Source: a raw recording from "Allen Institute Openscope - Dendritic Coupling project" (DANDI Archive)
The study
The project images layer 2/3 or layer 5 pyramidal neurons in mouse visual cortex at two depths at once. It asks whether coupling between apical dendrites and cell bodies depends on how well visual input matches predictions.

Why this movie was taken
It is one recording of many, not chosen for what it shows, so it may be uneventful. Awake, head-fixed male mouse 635489 (Cux2-CreERT2;Camk2a-tTA;Ai93, 159 days old), anteromedial visual area. GCaMP6f in layer 2/3 pyramidal neurons brightens as calcium rises with activity. Left panel: nominal depth 72 µm, aimed at apical dendrites (may include upper somata). Right panel: 181 µm, aimed at cell bodies. Contrast is fixed but set separately for each panel; a bright cell can ghost at the same spot in the other panel (crosstalk). Two-photon, 9.5 Hz, 3 raw frames averaged per movie frame (about 0.31 s each), 160 frames, 0 to 50.18 s. Blank screen 0 to 9.8 s; then regular Gabor sequences without violations (four 0.3 s images, 0.3 s blank, repeating every 1.5 s). Recorded running speed is 0 throughout. The authors motion-corrected and denoised the data; panels were trimmed and shrunk. Averaging blurs single 0.3 s images. Scale not recorded; picture may be rotated or mirrored.

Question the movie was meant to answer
How does calcium signal in each plane behave over time during the blank screen and the regular Gabor sequences, and is activity in the two planes related?

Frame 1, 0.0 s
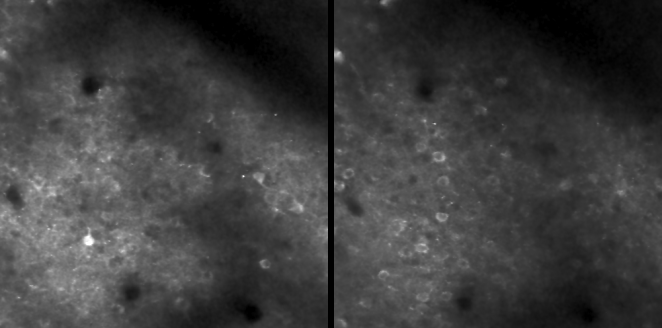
Layer 2/3 pyramidal neurons in this awake mouse's anteromedial visual cortex receive bottom-up visual input mostly on their basal and proximal dendrites, while their apical tufts, reaching toward layer 1, collect much of the feedback from higher areas. In other work, spikes and dendritic events let calcium in, and GCaMP6f brightens within tens of milliseconds and fades over several hundred. The experiment compares the tuft-level plane with the cell-body plane, first without images and then during a predictable Gabor sequence.

The deeper plane holds scattered somata that appear as rings, because GCaMP6f fills the cytoplasm but is largely kept out of the nucleus. The shallower plane is mostly a fine mesh of dendrites and axons, with bright puncta that are probably dendrites cut in cross-section. It also contains a few upper somata, some giving off a process, so its signal is not purely dendritic. Round dark gaps recur at nearly matching places in both planes, as expected of penetrating blood vessels or their shadows.

The screen is blank, and most somata glow only modestly, consistent with low resting calcium. One shallow cell is intensely bright throughout its body and process; it could be firing, or be chronically calcium-loaded or overexpressing the indicator. Only its behaviour over time can tell.

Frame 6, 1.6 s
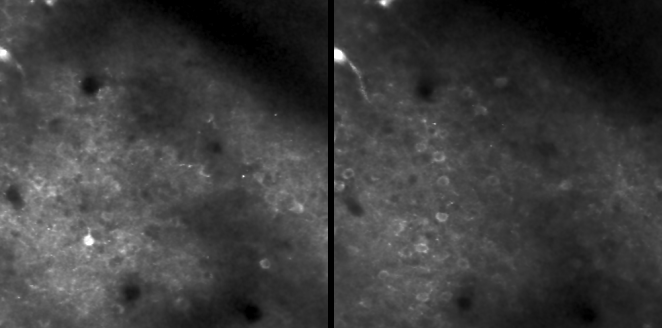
A deeper-plane neuron at the edge of the field starts a strong calcium event while the screen is still blank, so no image drives it. Its body and a long dendrite-like process stay dim until about 0.9 s, then brighten together by 1.3 s and further by 1.6 s. A burst of spikes that invades the dendrite, opening voltage-gated calcium channels along it, would probably do this, but 0.3 s averaging hides whether soma or dendrite led. A second bright structure at another edge also rises by 1.6 s.

Both rises have fainter counterparts at matching positions in the shallow plane. Crosstalk is the simplest explanation, so this is not evidence of coupling.

Meanwhile a shallow soma dims, mostly by 0.9 s, as expected if calcium is being cleared after earlier activity. The intensely bright shallow cell holds steady, which leans toward chronic loading or overexpression, though 1.6 s is short and its display may be saturated.

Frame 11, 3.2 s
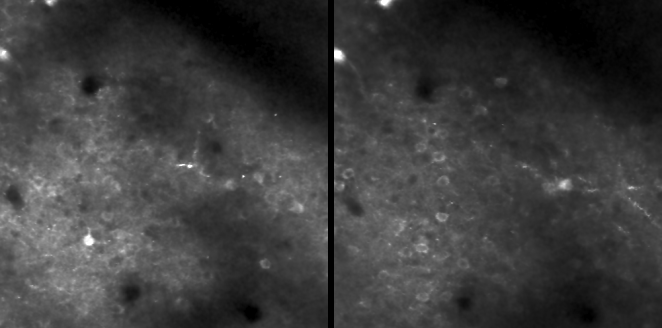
Under the still-blank screen, a second spontaneous event begins, this time involving both planes. A deeper soma and several beaded dendrites around it brighten faintly at 2.8 s and strongly by 3.2 s, as expected if spikes open voltage-gated calcium channels along the dendrites; whether all these branches belong to that cell is unclear. In the shallow plane, a branched dendrite brightens over the same two frames. It could be this neuron's apical arbor, or another cell's dendrite active at the same time. Crosstalk explains only part of this. The faint shallow blob over the deep soma changes by under a third as much as the soma, as a ghost would. The shallow dendrite changes about twice as much as the deep segment beneath it, so it is real shallow signal; that deep segment is also too bright to be only its ghost and is probably a dendrite passing below. The order of soma and dendrite is unresolved.

The earlier edge neuron's process fades steadily, consistent with calcium clearance, while its body remains bright and possibly saturated. The other edge structure briefly reveals a long thin process at 1.9 s, which has largely faded by 2.5 s, when fine shallow processes in the nearby corner flash once. The persistently bright shallow cell is still steady, favouring chronic loading or overexpression.

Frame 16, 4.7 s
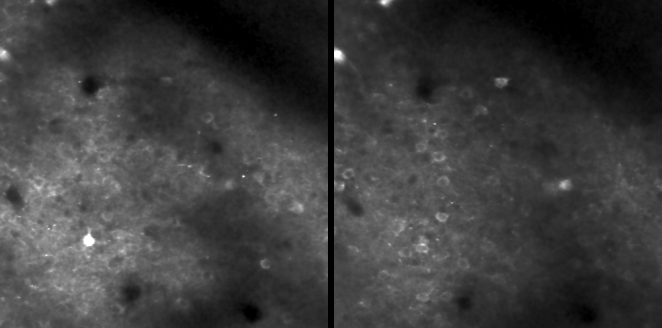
The spontaneous event is now ending, and calcium leaves the dendrites faster than the cell body. The deep beaded dendrites are still bright at 3.5 s, drop sharply by 3.8 s and are nearly lost in the background by 4.1 s, whereas the soma stays strong through 3.8 s and declines more gradually, remaining bright at 4.7 s. Thin dendrites have much membrane for little volume, so pumps can clear them quickly; the soma clears more slowly, though a few further spikes could also prolong its signal.

The shallow branched dendrite fades over about the same frames, leaving a faint row of puncta. Its matching time course suits one neuron's arbor or a shared burst; unproven continuity leaves this open.

A different deep soma, near the dark border, brightens by 4.7 s while the first declines. With the screen still blank, this is probably the start of another spontaneous event. The faint shallow signal at its position is probably a ghost. The intensely bright shallow cell also brightens at 4.4 to 4.7 s, most clearly at the base of its process (by roughly a third), so it is heavily loaded yet can still show a calcium rise; saturation hides how large the rise in its body is.

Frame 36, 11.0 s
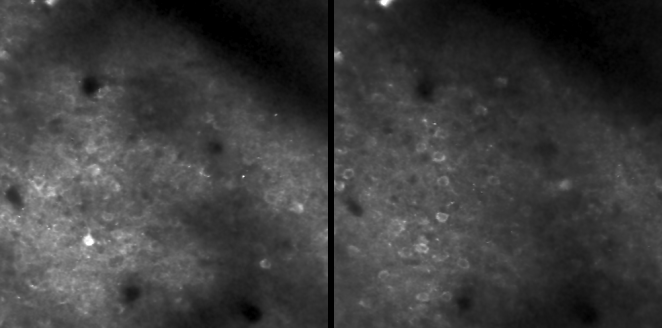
Scattered spontaneous firing continues to the end of the blank screen, and the first images do not recruit the population visibly. The deep soma near the dark border fades sharply by 5.7 s, so its burst was brief. The soma of the two-plane event falls to a low level by about 7 s and then fires weakly at 8.8 to 9.2 s. It rises to about a third of its earlier peak, while its shallow and deep dendrites brighten only slightly, as expected if a few spikes invade the branches poorly. In layer 5 neurons, about 40% of somatic events likewise fade on the way to the tuft (PMC6974354).

Other cells fire in turn without images: an upper soma from 7.3 to 7.6 s that then stays raised, a shallow cell near the lower edge over the same moments, a second upper soma at 7.9 to 8.2 s and another deep soma at 8.8 to 9.5 s with a probable shallow ghost.

Gabors begin at 9.8 s. The average signal of each plane changes by less than about 1% over the first sequence. The other edge structure is bright at 10.1 s, but its rise began by 9.5 s, before any image. The intensely bright shallow cell has settled back from its small rise at 4.7 s and is otherwise steady.

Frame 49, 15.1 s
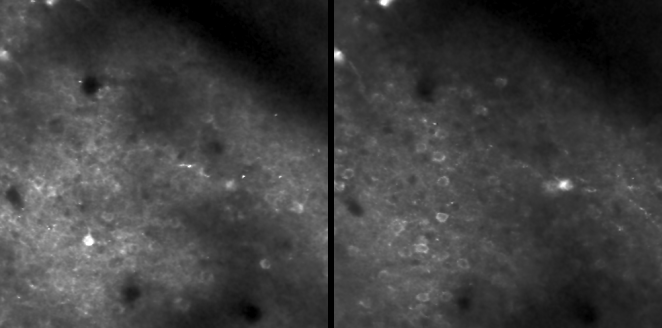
The deep neuron of the first two-plane event fires strongly again, about 12 s after its last strong burst and now during the Gabor sequence. Between 14.5 and 15.1 s its soma and beaded dendrites brighten, and the same shallow branched dendrite rises with them, along with at least one shallow punctum farther along. This repeated pairing supports one neuron's arbor, or cells that reliably fire together. The blurred shallow patch above the soma is probably a ghost, and the averaging still hides which compartment led.

The deep edge neuron with the long process had already burst by 12.3 s. Its process fades mostly by 13.3 s while the body stays bright, again showing faster clearance in the thin process. An upper soma in the shallow plane also lights up at 12.0 to 12.3 s but is dim by 13.3 s, with no clear deep partner; it is the upper soma that fired at 7.6 s under the blank screen.

These neurons do not rise at each repeat of the sequence, and all of them have fired strongly without images, so visual drive remains unproven.

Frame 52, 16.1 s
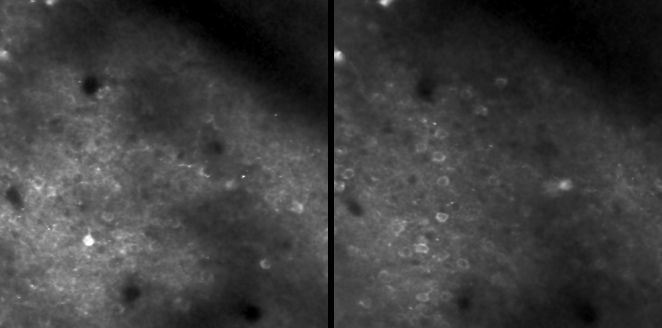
The burst in the paired neuron is over, and calcium is clearing from both planes. The deep beaded dendrites have already dimmed by 15.5 s and are nearly lost by 15.8 to 16.1 s, while the soma fades more gradually and stays above its surroundings. This repeats the order seen after the blank-screen burst, as expected if thin dendrites extrude calcium faster than the larger soma.

The shallow branched dendrite falls over the same frames to a faint trace, and a more distant shallow punctum fades with it. The shared rise and decay fit one neuron's arbor or co-active cells; crosstalk cannot produce the shallow dendrite, which changes more than the deep tissue beneath it. A nearer punctum stays bright, so it probably belongs to another structure or holds lasting indicator signal.

A new Gabor sequence begins at about 15.8 s, yet the neuron shows no renewed rise by 16.1 s and other somata change little. The interval is too short to rule out a delayed response.

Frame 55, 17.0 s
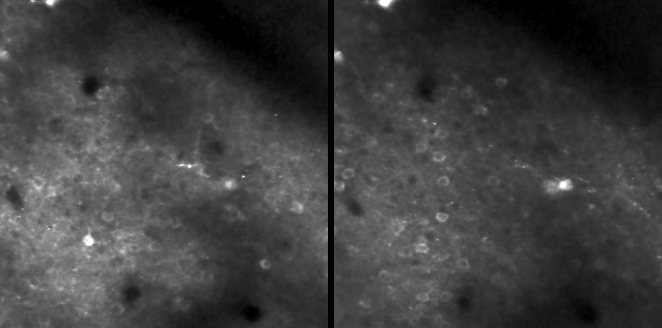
The paired neuron fires again about two seconds after its last burst, before its soma had fully cleared. Nothing rises clearly by 16.4 s. At 16.7 s the shallow branched dendrite and the deep beaded dendrites have both made about 60% of their rise, while the deep soma has made about 40% of its own; by 17.0 s all are at their peak. Deep and shallow branches lead equally, which fits calcium rising sooner in thin dendrites than in a bulky soma, as reported for layer 5 neurons (PMC6974354), and gives no sign that the tuft spiked first. This third strong joint rise strengthens the link between the two structures. The shallow blob over the soma is probably a ghost.

The last two bursts began within roughly the first second of consecutive Gabor sequences, which hints at visual drive, but this neuron also burst without images and two repeats could be chance.

The other deep edge structure also brightens at 16.7 s, when a fine process, possibly its own, appears; the process is fainter by 17.0 s. Most other somata stay unchanged, so activity remains sparse.

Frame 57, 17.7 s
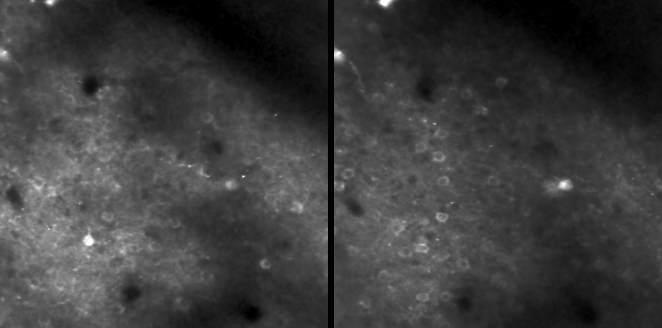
The paired neuron's third burst is over, and the usual clearance order returns: calcium falls first in the thin dendrites and later in the cell body. By 17.4 s the deep beaded dendrites have dimmed and the shallow branched dendrite is weaker; by 17.7 s the deep ones are nearly lost and the shallow one is a thin row of puncta, while the soma is only somewhat dimmer. A fine shallow branch beside the vessel shadow fades on the same schedule, so it may belong to the same arbor.

As this burst decays, a deep edge neuron begins another. Its body and long process are faint at 17.4 s and brighten together by 17.7 s, probably as spikes invade the dendrite. Faint shallow copies of both are best read as crosstalk.

The rise comes about 0.4 s after a new Gabor sequence starts near 17.3 s, but this region was also active without images. The paired neuron does not visibly fire again, and most somata stay quiet.

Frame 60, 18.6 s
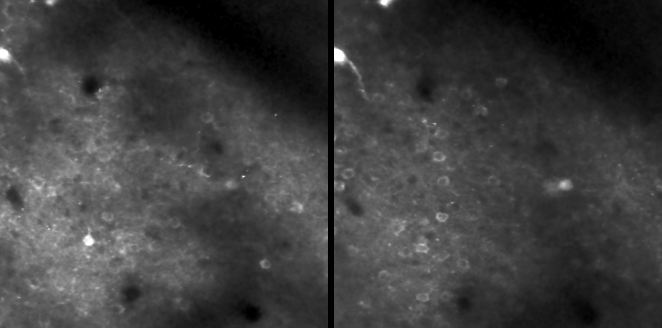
The deep edge neuron's burst deepens and holds, which suggests it keeps firing rather than giving one brief discharge. Its body and long process brighten further by 18.0 s. The process is still bright along its visible length at 18.6 s, although thin processes cleared within about a second after earlier bursts. Repeated spikes invading the dendrite probably keep calcium entry ahead of extrusion. The body looks saturated, so its peak is hidden. Its brighter shallow copy, with a faint process, rises and holds in step at the matching spot and remains best explained as crosstalk.

The paired neuron continues to clear: its deep soma dims gradually, and the shallow branched dendrite weakens to a faint trace, with no renewed burst in either plane. The edge neuron's activity therefore does not recruit it.

The edge burst spans most of one Gabor sequence, but this cell also fired under the blank screen and most somata remain unchanged, so visual drive is still unproven.

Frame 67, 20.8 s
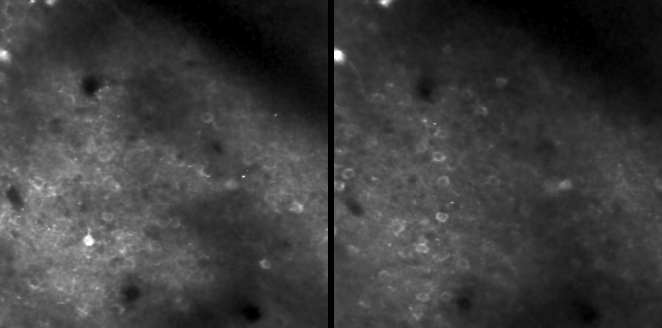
The edge neuron has stopped its sustained discharge, and its calcium clears in the order seen before. Its process is already dimmer at 18.9 s, faint by 19.3 s and almost lost by 20.2 s, while its body stays bright, though saturation could hide a partial fall. Loss of the process signal within about a second supports the idea that repeated spikes had been keeping it lit. The shallow copy fades on the same schedule, as crosstalk would.

As it clears, fine shallow processes in the nearby corner flash at 18.9 s, while the paired neuron is quiet, so their input is not tied to that cell.

The paired neuron's soma keeps declining slowly, and the shallow branched dendrite stays a faint row of puncta. Neither rises again, although new Gabor sequences begin near 18.8 and 20.3 s, which weakens the hint that each sequence drives this cell.

A small deep soma toward the dark border brightens at 20.2 to 20.5 s, to nearly three times its dim baseline, and is fading by 20.8 s, probably after a brief group of spikes. Its rise starts too close to the sequence onset to call it visual, and a faint shallow patch at its position is probably a ghost.

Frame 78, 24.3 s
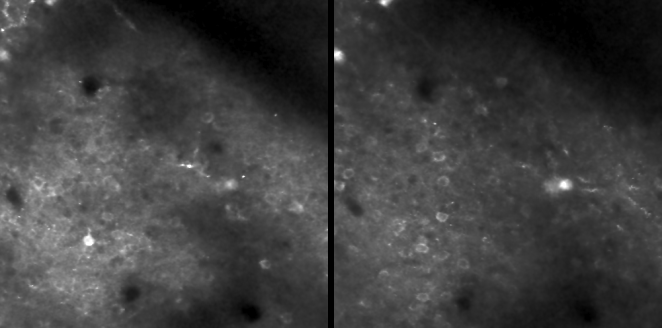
The paired neuron fires two more bursts, separated by roughly three seconds. By 21.5 s its deep soma, a few beaded dendrites and the shallow branched dendrite are bright. The dendrites are nearly lost by 22.1 s, while the soma declines gradually until 23.7 s, repeating the faster clearance in thin branches. By 24.3 s all three are bright again, with more of the deep dendrites visible, probably because more spikes invade them. This consistent pairing strengthens the case for one arbor or reliably co-active cells.

A second two-plane pair appears beside a vessel shadow: at 21.1 to 21.8 s a short shallow process and a deep punctum a short way to its side brighten and fade together. They are offset, so simple crosstalk does not link them; dendrites of one cell are possible.

Shallow processes in the far corner also brighten at both 21.5 and 24.3 s and are weaker between. They may share input with the paired neuron, but they flashed at 18.9 s without it, so the overlap could be chance.

Both bursts appear within sequences that began near 20.3 and 23.3 s, yet no comparable burst is seen in the one starting near 21.8 s. Visual input may therefore bias firing without reliably driving it, though spontaneous bursting remains sufficient. Most other somata change little.

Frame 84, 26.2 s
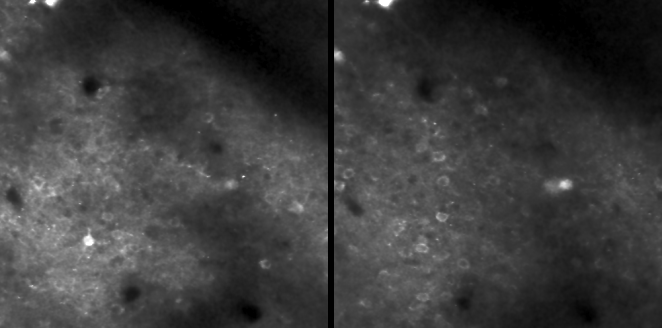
The paired neuron's burst peaks and ends: its deep and shallow dendrites are still strong at 24.6 s, drop by 24.9 s and are mostly lost by 25.2 s, while the soma declines more slowly, clearly dimmer only by 26.2 s, though its brightest part saturates until 25.6 s. A small cluster of curled shallow processes, bright at 24.3 to 24.6 s, disappears with these dendrites. It may be more of the same arbor or a co-active cell. The shallow corner processes fade over about the same time, consistent with a brief shared input, though not proof of one.

The other deep edge structure, not the neuron with the short thick process, is active as this burst wanes. Its body rises by 24.3 s, and the long thin process, possibly its own, appears at 24.6 s, is clearest at 24.9 s, weakens, holds on until 25.6 s and is lost by 26.2 s, which suggests prolonged or repeated spiking; its saturated body stays bright. This begins before the sequence at about 24.8 s, so that sequence did not trigger it, although a delayed response to the preceding images remains possible. The paired neuron fires no further burst during the new sequence, again arguing against reliable drive.

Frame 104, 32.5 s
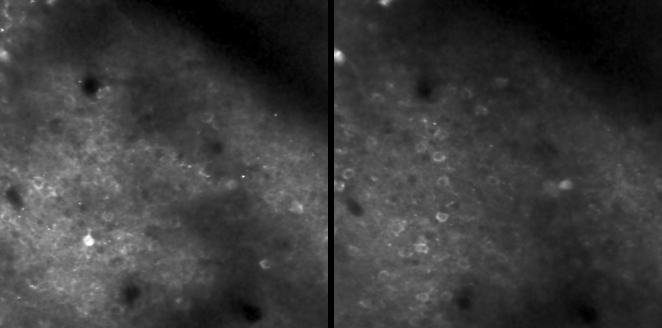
The paired neuron fires another strong two-plane burst, soon after the deep edge neuron has burst. The edge neuron's body and process are dim at 27.1 s and intense by 28.4 s; the process is only partly lit at 29.4 s, then fades to a faint trace, while the body dims more slowly, as expected of faster clearance in thin branches. A matching shallow copy appears at 28.4 s, as crosstalk would produce.

The paired neuron's soma dims until 29.0 s, rises slightly at 29.4 s and is intense at 29.7 to 30.0 s. The shallow branched dendrite and the deep dendrites near the soma brighten at 29.7 s and are mostly lost by 30.3 s, while the soma is still bright and falls over the next two seconds. The side branch and the farther deep dendrites brighten less than in earlier bursts, probably because fewer spikes reached them. The edge neuron's burst came more than a second earlier, and each cell has also fired without the other, so no sequential link is shown. The rise falls early in the sequence starting near 29.3 s, but other bursts fell at different moments.

Shallow corner processes are brighter at 32.2 to 32.5 s while the paired neuron is quiet, which further weakens the idea of a consistently shared input.

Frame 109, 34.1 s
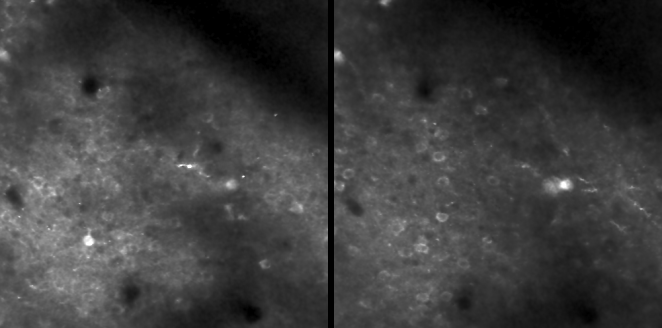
The paired neuron fires another strong burst after several quiet seconds. Its soma holds at a low level until 33.5 s. At 33.8 s the shallow branched dendrite has made about half of its rise and the deep dendrites near the soma about 40%, while the soma has made about a quarter; by 34.1 s all are intense and the deep dendrites stand out on several sides. This repeats the 16.7 s order, and because deep branches lead the soma too, it probably reflects faster calcium rise in thin branches and does not prove a tuft spike came first. The side branch by the vessel shadow and the curled shallow processes join by 34.1 s, which supports their belonging to this arbor or to a reliably co-active cell. The shallow blob over the soma remains a probable ghost, but the shallow dendrite is too bright to be one.

A sequence starts near 33.8 s, too close to the first rise for a convincing visual response. The shallow corner processes had already faded by 33.5 s, before this burst, further weakening the shared-input idea. Most other somata stay unchanged.

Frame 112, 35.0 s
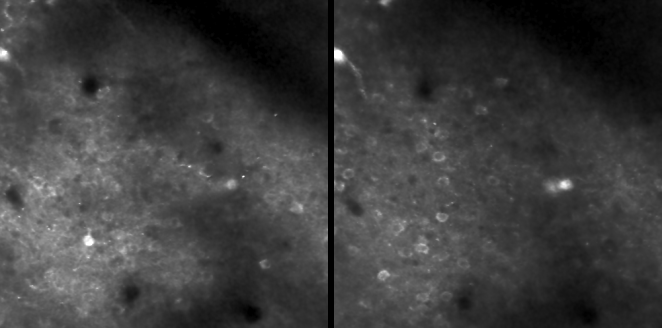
The paired neuron stops bursting, and its calcium again clears first from thin branches. Its deep dendrites weaken by 34.4 s and are nearly lost by 34.7 s. The shallow branched dendrite shrinks to a row of puncta, and the side branch and curled processes disappear with it, so the whole set rises and falls together, as one arbor or tightly co-active cells would. The soma stays bright, dimming only slightly.

As this burst wanes, the deep edge neuron fires: its process, only a faint trace through 34.4 s, brightens with its body by 34.7 s and further by 35.0 s. The shallow copy follows, as crosstalk would. An edge burst also followed a paired-neuron burst near 17.7 s, but none did after those near 15 and 21.5 s, and at 28.4 s the edge neuron fired first, so a sequential link could be chance. This rise comes about 0.9 s into the sequence, whereas the one at 17.7 s came after 0.4 s, which argues against fixed visual timing.

A separate deep soma brightens from 34.7 s, probably with a few spikes; most others stay quiet.

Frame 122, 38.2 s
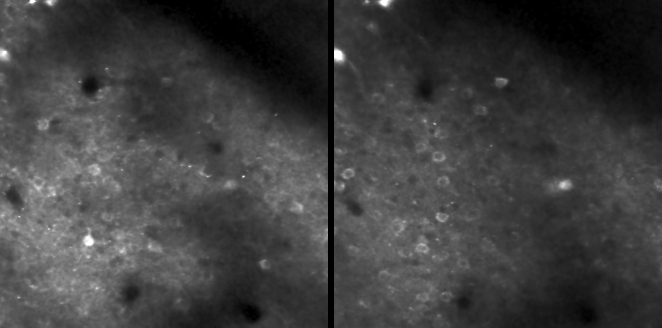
Several cells in both planes become active within about a second after a quiet stretch, and the paired neuron joins them only weakly. Its deep soma dims gradually until 37.2 s, then rises modestly at 37.9 to 38.2 s, while the shallow dendrite brightens only slightly, probably because a few spikes invade it poorly. It shows no burst in the sequence near 35.3 s and only this weak, late event in the next, again arguing against reliable visual drive.

The deep edge neuron's process fades by 36.0 to 36.6 s, then brightens again by 37.2 s and is clear at 37.6 s before weakening, so the cell probably fires a second spike group. The shallow corner processes and a fine branch near the dark border are clearest at 36.0 to 36.3 s, between these groups, so they do not simply copy that cell.

The deep soma near the dark border fires at 37.6 to 37.9 s with a probable shallow ghost. By 37.9 s two upper somata in the shallow plane light up without obvious deep partners, while the other deep edge structure and its ghost intensify. Spiking within these somata probably explains the shallow rises, not tuft activity. Their joint appearance, late in the sequence, could reflect shared input or chance.

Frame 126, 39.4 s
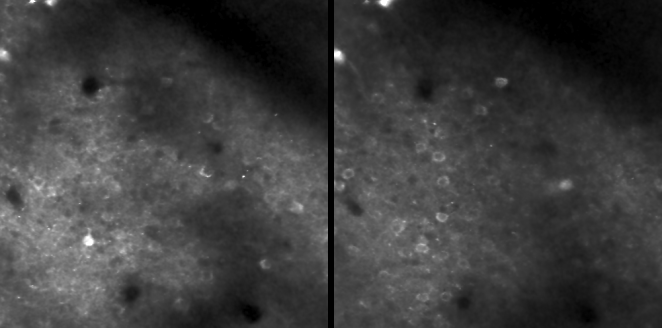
The upper somata that lit together at 37.9 to 38.2 s are already quiet. Both are mostly back in the background by 38.5 to 38.8 s, so each probably fired only a few spikes and cleared its calcium quickly. Their activity peaked before the sequence starting near 38.3 s, so that sequence did not trigger it.

Single-frame activity continues in the shallow plane: a patch near the dark border brightens at 38.5 s and a small structure beside the vessel shadow at 38.8 s. Neither lasts or has an obvious deep partner, as expected of brief local inputs or a few spikes in other cells.

The paired neuron's soma falls back from its weak event, and its shallow ghost fades with it. Its shallow branched dendrite keeps a bright hooked segment, perhaps slightly stronger by 39.4 s, but no burst follows. The deep soma near the dark border fires a second, smaller time at 39.1 s before it has cleared. Nearly a full sequence thus passes without visible population recruitment.

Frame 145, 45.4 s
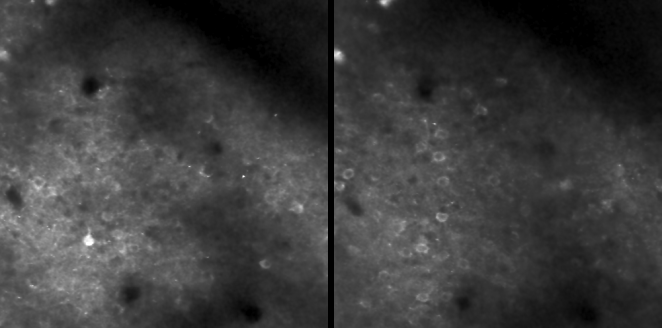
The paired neuron has gone quiet, and activity passes to a series of other cells. Its deep soma declines almost to background by 45.4 s without the slow after-signal a strong burst would leave, so it probably missed four successive sequence onsets, further evidence against reliable visual drive. The deep soma near the dark border also clears, mostly by 42.3 s. The edge neuron's process brightens modestly at 40.4 s and is largely lost by 42.3 s, probably after a few more spikes.

Deep somata then fire one after another. One brightens at 42.6 to 42.9 s and is back near baseline by 43.6 s. A ring-shaped soma peaks at 43.2 s, with a probable shallow ghost, and is dimmer by 44.5 s. A previously quiet deep cell then becomes active: a bright spot at 43.6 s gives way at 44.5 s to a soma-like body with nearby processes, fading by 45.4 s. Shallow puncta and curled branches rise over the same period. Some match the deep position and may be crosstalk, while others could be its dendrites or co-active input. One occurrence cannot establish coupling.

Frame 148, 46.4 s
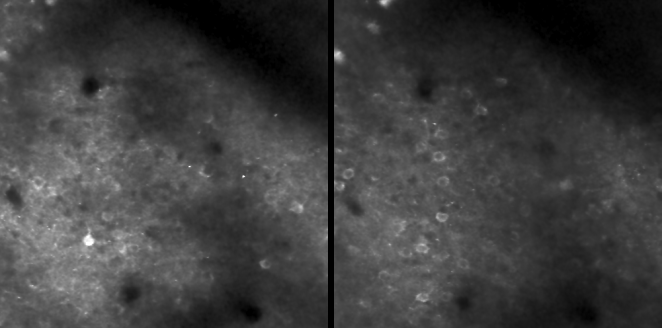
A few deep cells signal briefly and in turn while the population stays near baseline. A small deep cell, on the side of the field away from the saturated edge cells, starts to brighten at 45.4 s, peaks at 45.8 s, weakens by 46.1 s and is close to background by 46.4 s. So quick a rise and fall fits a few spikes followed by rapid clearance. It lies two to three soma widths from the cell that lit at 44.5 s, so it is a different neuron. No distinct shallow partner rises with it.

By 46.4 s a different deep structure near the edge cells is clearly brighter, probably as another neuron starts to fire, and a ring-shaped soma near the lower edge is modestly up. A sequence begins near 45.8 s: the first cell was already rising before it, so that sequence did not trigger it, and the later ones could be delayed responses or spontaneous.

The paired neuron does not burst, and its shallow hooked segment dims slightly. The bright shallow cell stays steady, so this interval adds no evidence for coupling.

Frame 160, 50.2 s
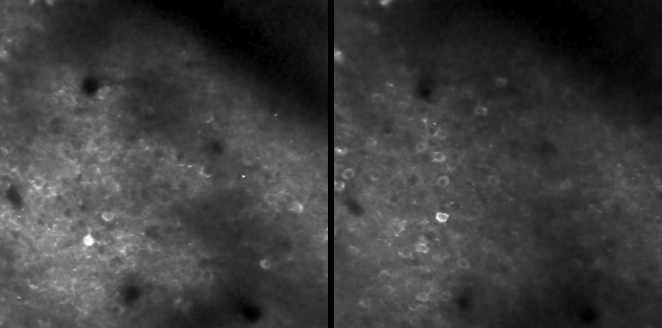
The population stays near baseline through the last sequences, with only brief, scattered calcium events. The deep structure near the edge cells peaks at 46.7 s and is nearly gone by 47.3 s, and the ring-shaped soma near the lower edge fades within a second, as expected after a few spikes.

The two-plane pair beside the vessel shadow fires again. Its deep punctum glows first at 47.7 to 48.0 s with little shallow change; at 48.6 to 48.9 s the punctum and the short shallow process brighten together, then fade gradually, the shallow one still slightly raised at 50.2 s. They also rose together at 21.5 s. They are offset, so simple crosstalk does not explain the pair, and dendrites of one active cell are likely. Their joint rise precedes the sequence near 48.8 s, so those images did not cause it.

By 50.2 s a deep ring-shaped soma fires more strongly, without lit dendrites. Its shallow counterpart sits at the same position and is probably a ghost. The rise starts at 49.9 s, late in the sequence, so a delayed response to its images or spontaneous firing both fit.

The bright shallow cell stays nearly constant. Overall, activity is sparse and not reliably driven by the sequences; the paired neuron gives the best evidence that the planes are related.

